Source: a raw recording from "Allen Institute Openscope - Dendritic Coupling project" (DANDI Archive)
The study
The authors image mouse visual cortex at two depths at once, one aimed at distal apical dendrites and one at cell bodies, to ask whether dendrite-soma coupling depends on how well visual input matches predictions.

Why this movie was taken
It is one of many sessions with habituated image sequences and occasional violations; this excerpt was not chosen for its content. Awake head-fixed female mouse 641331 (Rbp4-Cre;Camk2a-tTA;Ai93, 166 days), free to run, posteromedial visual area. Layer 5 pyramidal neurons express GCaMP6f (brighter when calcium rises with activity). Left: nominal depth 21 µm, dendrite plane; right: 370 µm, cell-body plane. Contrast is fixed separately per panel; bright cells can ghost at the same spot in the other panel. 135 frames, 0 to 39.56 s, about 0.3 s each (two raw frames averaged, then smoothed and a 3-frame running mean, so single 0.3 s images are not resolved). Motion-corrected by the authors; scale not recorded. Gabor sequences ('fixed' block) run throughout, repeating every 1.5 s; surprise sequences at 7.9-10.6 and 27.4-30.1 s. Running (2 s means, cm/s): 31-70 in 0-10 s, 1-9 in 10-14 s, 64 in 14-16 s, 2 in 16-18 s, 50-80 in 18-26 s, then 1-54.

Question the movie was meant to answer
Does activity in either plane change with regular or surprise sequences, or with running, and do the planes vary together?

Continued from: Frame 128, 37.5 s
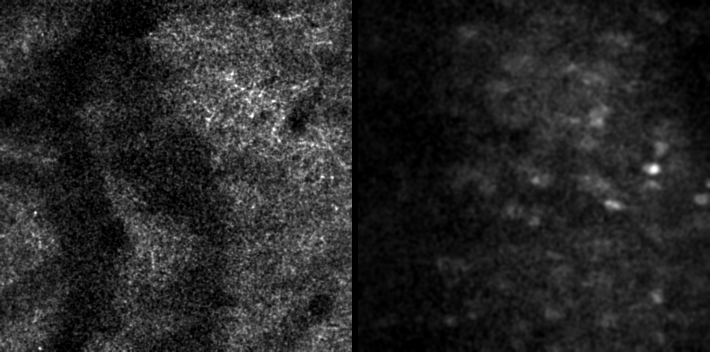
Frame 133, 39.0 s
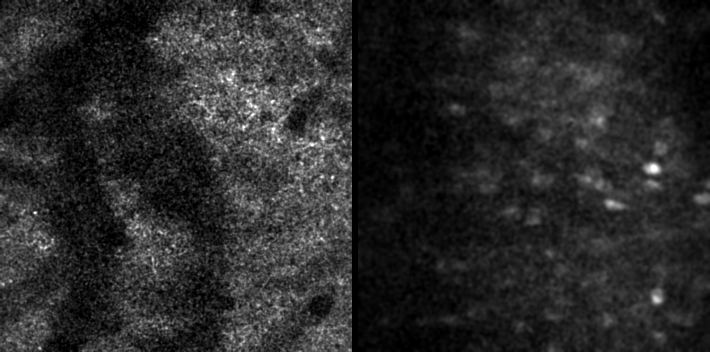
Layer 5 output stays low overall, with two outlying somata becoming active while most of the central group remains dim. One isolated soma emerges by 38.4 s and remains visible at 39.0 s. A distant soma, dim at first, strengthens mainly from 38.7 s, which probably reflects new spikes. The steadily bright soma holds, again arguing against plane-wide focus loss. Regular sequences are running about 9 s after the last surprise, so these look like the same staggered baseline activity.

In the tuft plane, a patch grows within the vessel shadow at the emerging soma's matching position, so bleed-through is likelier than coupling. The beaded network near the small vessel thins, while a short segment stands out at 38.1-38.4 s and then an oblique process along the vessel's edge. Branch calcium may be ending in some branches and rising in others. The diffuse signal dips and recovers in both planes together between about 38 and 39 s while the mouse is nearly still, so this shared fluctuation does not need running. The thick dendrite and its pale soma stay quiet, leaving these somatic rises without a clear tuft partner.

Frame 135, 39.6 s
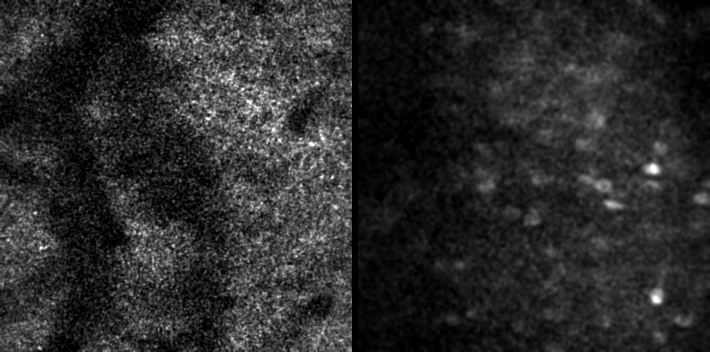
Layer 5 activity stays low and staggered to the end of the recording, with a few somata changing separately during regular sequences. The distant soma brightens further by 39.6 s, probably from added spikes, and a thin process, probably a proximal dendrite, is visible beside it. A central soma resolves into a ring around its GCaMP-poor nucleus, and a pale outlying one strengthens. The isolated soma that emerged at 38.4 s is much weaker by 39.3 s, as a brief calcium signal decaying would be. The tuft patch matching it weakens too, which fits bleed-through. Other tuft segments change little, and the last image averages fewer raw frames, so fine outlines there are noisier.

Overall, somata fired in shifting subsets during both running and slowing, without a clear population response to either surprise. Against that background, one thick tuft dendrite and one pale soma rose together five times, with the dendrite about 0.2-0.3 s ahead. This is good evidence that activity at the two depths can be coupled, most simply within one neuron, but the excerpt does not trace the connection. Nor does it show that surprise or running changes the coupling.

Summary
Layer 5 pyramidal neurons send apical dendrites from deep somata to tufts beneath the pia. In other work, tufts receive feedback and can promote somatic bursts, while somatic spikes can travel back up. Here, small, changing subsets of somata fired in turn for about 40 s, each typically brightening and then fading as GCaMP6f decayed. Several rose nearly together at 7.4-7.7, 13.0-13.3, 18.0-18.6 and 23.0-23.6 s. Single cells burst strongly at 16.2-16.5, 25.1, 31.3 and 32.8-33.1 s. Many somata quieted before the second surprise (27.2 s), and output was mostly low from 37.5 s.

In the tuft plane, branches lit for about a second and faded. One thick dendrite lit five times (9.2, 15.2, 22.7, 25.7 and 30.1 s), each time with a large pale soma 0.2-0.3 s behind it. The fine pattern elsewhere stayed aligned, so calcium explains most branch events better than brain movement does; small axial shifts remain possible. Some tuft patches matched bright somata and were mostly bleed-through.

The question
The movie answers this partly. Somatic activity showed no clear population response to either surprise, and no sustained lift during running (for example 19.2-22.7 s). Some clusters fell near run onsets (13.3, 18.6 s), but that of 23.6 s did not. Across the population, burst onsets were spread evenly over the 1.5 s sequence. Tuft branches strengthened during the second surprise (28.3-29.5 s), yet others did so during regular sequences (13.3, 15.4, 22.7 s).

The planes do vary together in two ways. The thick dendrite and pale soma were strongly correlated (0.86 with the soma one frame later), during both surprise and regular sequences. The diffuse signal of the two planes also rose and fell together (correlation 0.89), without following running. It did so in two other sessions of this mouse in which it hardly moved, so this could be neuropil calcium, leakage between planes or a common optical change. Two surprises are too few to test whether either alters coupling.

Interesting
1. A thick tuft dendrite and a pale soma rose together in all five of the dendrite's events, at different positions in the two planes, so bleed-through is unlikely. One neuron is the likeliest reading, since in V1 almost all tuft events are also seen in the soma [PMC6974354]. Shared input to separate cells is the main alternative, because other somata joined some of the events. Confidence in the pairing is high, in a single neuron moderate. Thin dendrites can report calcium sooner, so the tuft's lead does not show where events began. A z-stack tracing the dendrite, with faster imaging, would test this.

2. The dendrite's five rises all came 1.0-1.25 s after a sequence began, around the fourth image, though most sequences evoked none; two fell in surprise sequences. Chance alignment is about 0.002 for one dendrite, but it was noticed after the fact, so confidence is low to moderate. Many more sequences would settle whether it responds to late images or to their violation.

3. One soma burst repeatedly (5.3, 13.3, about 18.6, 26.0, 33.1-33.7 s) while its immediate neighbour stayed bright throughout. The first may share recurring input; the second may fire steadily or have high indicator expression or resting calcium. I am confident of the contrast, not its cause. Targeted electrical recording with a calcium-independent expression marker would separate these.

